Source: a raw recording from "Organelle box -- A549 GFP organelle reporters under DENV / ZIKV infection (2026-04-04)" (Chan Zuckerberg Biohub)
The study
Live A549 human lung adenocarcinoma cells, each well carrying one GFP-tagged organelle marker, were imaged in 3D every 6 h on a spinning-disk confocal, uninfected or infected with Dengue or Zika virus, generally one well per condition. The collection allows organelles and cell shape to be compared across conditions.

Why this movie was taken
It is one of 8 fields of the uninfected control (well C1) for the NCLN marker; it was not chosen for what it shows and may be uneventful. No virus was added to this well. Left: GFP-tagged NCLN, a marker for endoplasmic reticulum, as a maximum projection that may not span the cells' whole depth. Right: label-free phase of the same field, one plane, reconstructed from brightfield. Both are grey; no nuclear or membrane channel is shown. 0.352 µm per pixel, each panel about 210 µm wide. Only 5 frames, at 0, 6, 12, 18 and 24 h after the first frame, so cells can move, divide or detach unseen between frames. Fluorescence is reduced in size and shown at fixed contrast with gamma 0.7; the brightest parts can saturate. Bleaching, drift and focus are uncorrected. Fields of one well may overlap and are not independent replicates.

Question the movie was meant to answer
Without infection, do the NCLN-GFP signal and the cells' shape, number and arrangement change over 24 h, and if so how?

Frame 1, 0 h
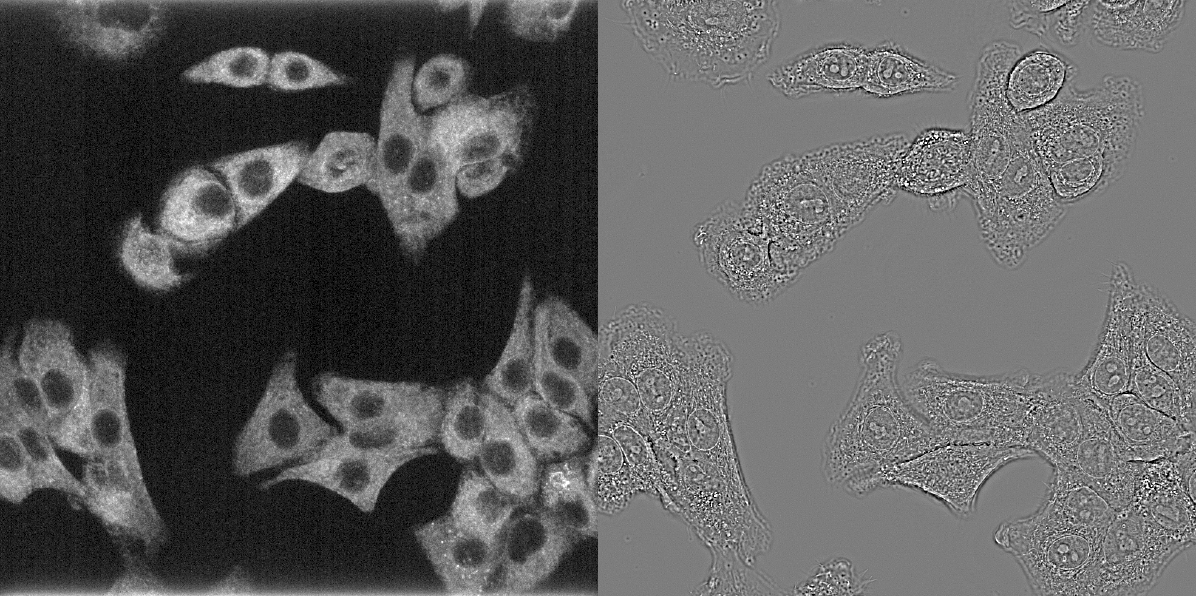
These are A549 cells, an epithelial lung adenocarcinoma line that spreads on the substrate, crawls, divides and gathers into islands. The tagged protein, NCLN (nicalin), sits in the ER membrane. In other work it partners with NOMO and TMEM147 at the Sec61 translocon, where ribosomes help insert multi-pass membrane proteins. Dengue and Zika remodel ER membranes to build replication sites, so this uninfected well asks how much the ER and cell layer change through growth and movement alone.

At 0 h the cells are subconfluent, in several islands with bare substrate between them. NCLN-GFP fills the cytoplasm and leaves the nuclei as dark ovals, as expected for ER; individual tubules and sheets are not resolved in this projection. The signal tends to be stronger around nuclei and in compact cells and fades toward thin edges, probably because thicker cytoplasm stacks more ER, though expression may also vary.

Most cells are flat, with tapered or concave free edges suggesting traction between adhesions. Two tapered cells joined end to end could be recent daughters. A few are compact with sharp phase borders; one, bridging two islands, lacks a clear dark nucleus and may be near mitosis, or simply rounded over its nucleus. I see no widespread blebbing or detachment.

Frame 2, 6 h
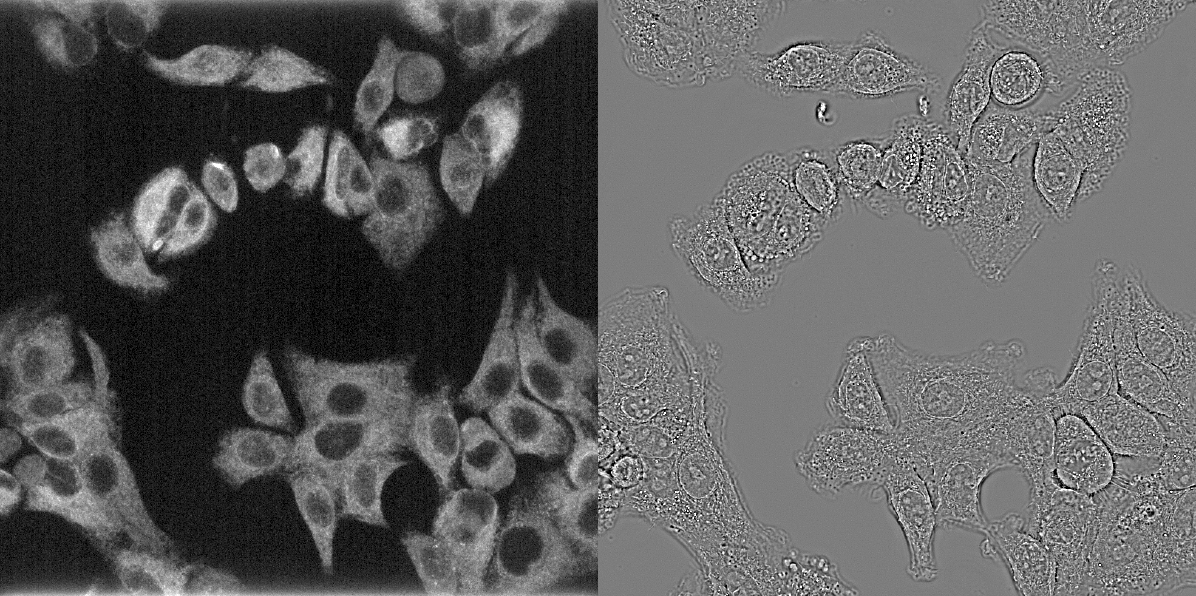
The layer is growing and rearranging, and division is the likeliest source of the extra cells: cells and their lamellae now cover nearly two thirds of the field, against about half at 0 h. Where one compact cell bridged two islands at 0 h, two small cells now sit side by side, each with a bright NCLN-GFP patch at its edge; they are possibly its daughters, but six unseen hours leave migration possible. In the central lower island, smaller cells now occupy places held by larger ones, again suggesting division.

Two cells may be in mitosis now. In the lower right island, a compact cell has a dark bar across its middle, as expected if ER is excluded from a metaphase plate. Near the top, a round cell, probably the compact cell that had a clear nucleus there at 0 h, shows no dark nucleus in NCLN-GFP and no nuclear outline in phase, fitting nuclear envelope breakdown, though dying cells can look similar. A missing dark nucleus is weak evidence alone: the tapered pair has lost its dark nuclei too, yet phase still outlines both, probably because ER above or below them fills in the projection. The same caution applies to the compact bridging cell at 0 h.

NCLN-GFP still fills the cytoplasm in most cells; the few bright patches could be stacked ER in thick or folded edges. One cell has several dark, signal-rimmed compartments, perhaps vacuoles or a lobed nucleus.

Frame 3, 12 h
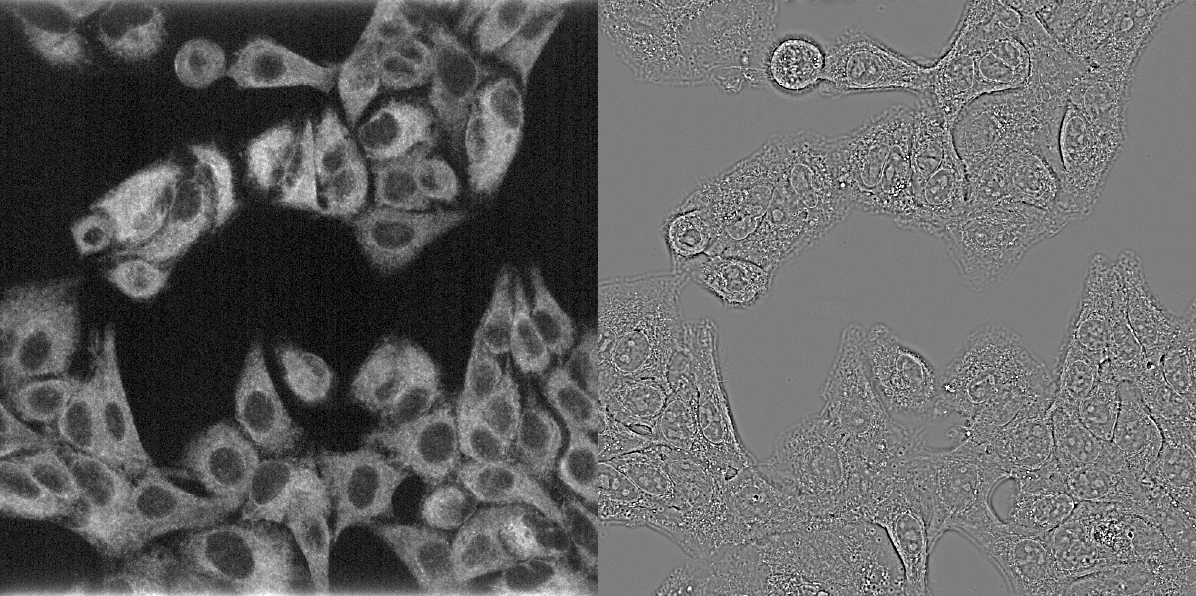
The layer is still dividing, and its islands are merging. The cell with the dark midline bar at 6 h has given way to smaller interphase cells, so it probably completed mitosis. Near the earlier round cell's place, two small nuclei lie pressed together inside one curved phase outline; that cell probably divided its nucleus, but the pair could be two tightly apposed daughters or one binucleate cell. One of the tapered pair has now rounded up with a sharp border and no nuclear outline in phase, while its partner, whose dark nucleus is clear again, stays spread and reaches the upper right island. If the round cell is in mitosis, the pair were probably not fresh daughters at 0 h, since A549 cells usually take about a day to cycle.

Crawling and spreading have closed the lower gap between the left and central islands, and thin lamellae from the left group now touch the upper left island. The central island's broad edge cell is no longer recognisable; a bay and several compact cells occupy its place. Phase shows the upper chain as one sheet, even where NCLN-GFP is dark, probably because thin lamellae hold little ER. NCLN-GFP still surrounds dark nuclei, with no consistent redistribution.

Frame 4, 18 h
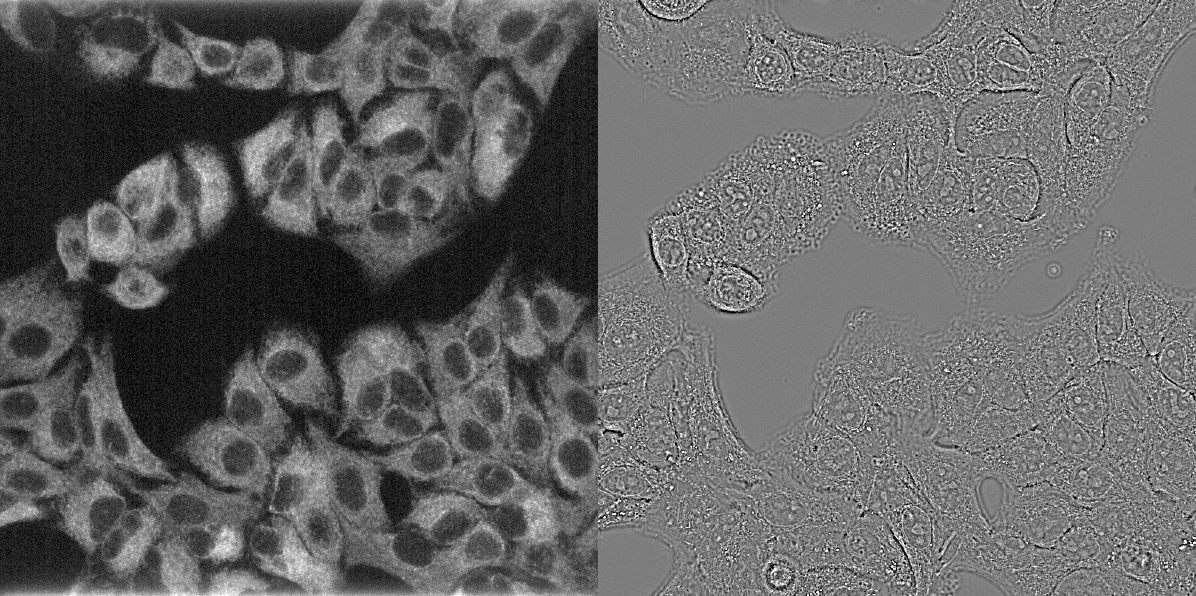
The cells are still adding to the layer and spreading into bare substrate. The rounded cell near the top has gone: a chain of small interphase cells, more than the two cells there at 12 h, now links the upper left group to the upper right island. Division probably produced at least two of them, supporting the mitosis reading, though neighbours may have crawled in. Another rounded, sharp-bordered cell sits on the upper left group at the field's edge, possibly a new mitosis.

In the central bay, the compact cell has flattened against its neighbours, and its ER footprint has grown from about 300 to 550 µm². Its blurred nucleus is now a clear dark oval, its NCLN-GFP is about a fifth dimmer and more even, and phase shows a continuous sheet where there was a cleft. The layer as a whole hardly dimmed over this interval, so bleaching is an unlikely cause; this supports cell thickness as a major influence on ER brightness, without requiring less NCLN. By contrast, the small cell beneath the upper left island is still compact, but phase outlines its nucleus, so it is more likely a poorly spread interphase cell than a mitotic one; A549 mitosis averages about 30 min in other work [PMC3180452].

The upper island has extended a thin lamella across the large central gap, and in phase its tip just reaches the lower layer, dividing the bare space in two. NCLN-GFP is at background in this narrow bridge, so plasma membrane and cytoplasm have crossed ahead of detectable ER. Most cells keep the same perinuclear ER pattern.

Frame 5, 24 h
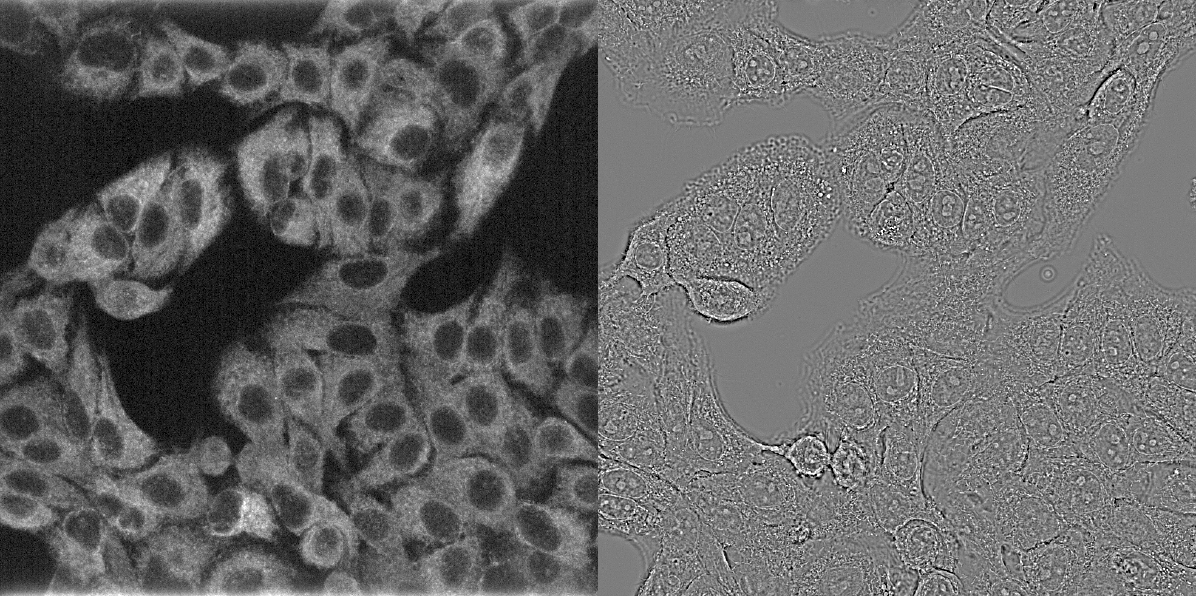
Cell bodies and their ER have followed the thin lamella across the central gap, turning that narrow contact into a broad bridge between the upper and lower islands, with bare openings on either side. The broad bridging cells have clear oval nuclei and dim, even NCLN-GFP, as expected if their ER is stretched through thin cytoplasm. The small bare hole in the lower layer has closed too, and the contact between the upper left island and the left group has thickened.

At the inner edge of the remaining bay, two small round cells sit side by side, where spread cells with clear nuclei lay at 18 h. Neither shows a dark nucleus, so they are possibly daughters late in division; their rough phase borders also fit two detaching or dying cells. The compact cell beneath the upper left island has elongated but still not flattened.

Over 24 h, the uninfected layer became more crowded and connected, with cells and lamellae going from about half to about 85% of the field, while ER stayed mainly perinuclear. Its brightness varied with cell shape, without consistent reorganisation; typical NCLN-GFP brightness fell by about a quarter, which could reflect spreading or bleaching.

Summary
A549 cells grow by dividing, then crawl and spread until their islands join. NCLN-GFP marks the ER, which fills the cytoplasm around dark nuclei. At 0 h the islands were separated by bare substrate. At 6 h one cell had a dark midline bar, as expected if ER is excluded from metaphase chromosomes, and another was round with no nucleus visible in NCLN-GFP or phase. By 12 h smaller interphase cells lay where the first had been, so it probably divided; near the second lay two nuclei inside one outline, either apposed daughters or a binucleate cell. One of the tapered pair had rounded up. By 18 h a chain of cells linked the upper groups, probably including that cell's daughters, and a thin lamella without detectable ER had just crossed the central gap. By 24 h broad, spread cells with ER filled that bridge, and the small hole in the lower layer had closed. The visible nuclei slightly more than doubled by eye, from about 35 to about 80, although cells also crossed the field's edges. No division was caught from start to finish. ER looked brighter in compact cells and dimmer in flat ones, probably because thicker cytoplasm stacks more of it.

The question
Partly answered. Cell number and arrangement clearly changed: separate islands at 0 h, covering about half the field, became a crowded, connected layer covering about 85% at 24 h. Lower islands merged and the left group touched the upper left island by 12 h; the upper chain and a thin central bridge formed by 18 h, and the bridge broadened by 24 h. Individual cells rounded, flattened or elongated, without one shape change shared by all. NCLN-GFP stayed mainly perinuclear in every frame, with no consistent reorganisation, although nuclei in compact cells could be hidden by ER in the projection. Its brightness followed cell shape, most clearly when the central compact cell flattened and dimmed by about a fifth between 12 and 18 h while the layer hardly dimmed. Typical brightness fell by about a quarter over 24 h, and less in two other uninfected fields of the well. Whether NCLN amount changed is not answered, since spreading, bleaching, focus and a projection all affect brightness. Fine ER structure is unresolved, and one field cannot represent the well.

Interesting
1. ER-poor margins. At 12–24 h phase shows continuous cytoplasm between upper groups where NCLN-GFP is only about a fifth to a quarter of its typical level, and the first central bridge at 18 h has none above background. Advancing lamellae may be too thin for much ER, or actin flow may keep ER back. I am fairly sure of the pattern, not its cause. Actin and microtubule labels with a cytosolic volume marker would test it.

2. Nested outlines. Some upper-island cells show curved internal borders or several dark compartments at 6–24 h, and one pair of nuclei stays pressed together inside one curved outline from 12 to 24 h. These could be binucleate cells after failed cytokinesis, cell-in-cell structures (which can follow mitosis in some adherent cancer lines [PMC5505699]), vacuoles, lobed nuclei or overlapping cells. Confidence in any one cause is low; membrane and DNA labels in full 3D stacks, imaged every few minutes, would separate them.

3. A persistently compact group. The left-hand upper group stays brighter than the spread lower layer through 24 h while both gain cells, though the difference narrows from nearly 30% to under 20%. Weaker adhesion, stronger cell–cell cohesion or inherited expression differences could explain this. I am moderately sure of the difference. Tracking lineages while measuring cell height, summed GFP and focal adhesions would test these.

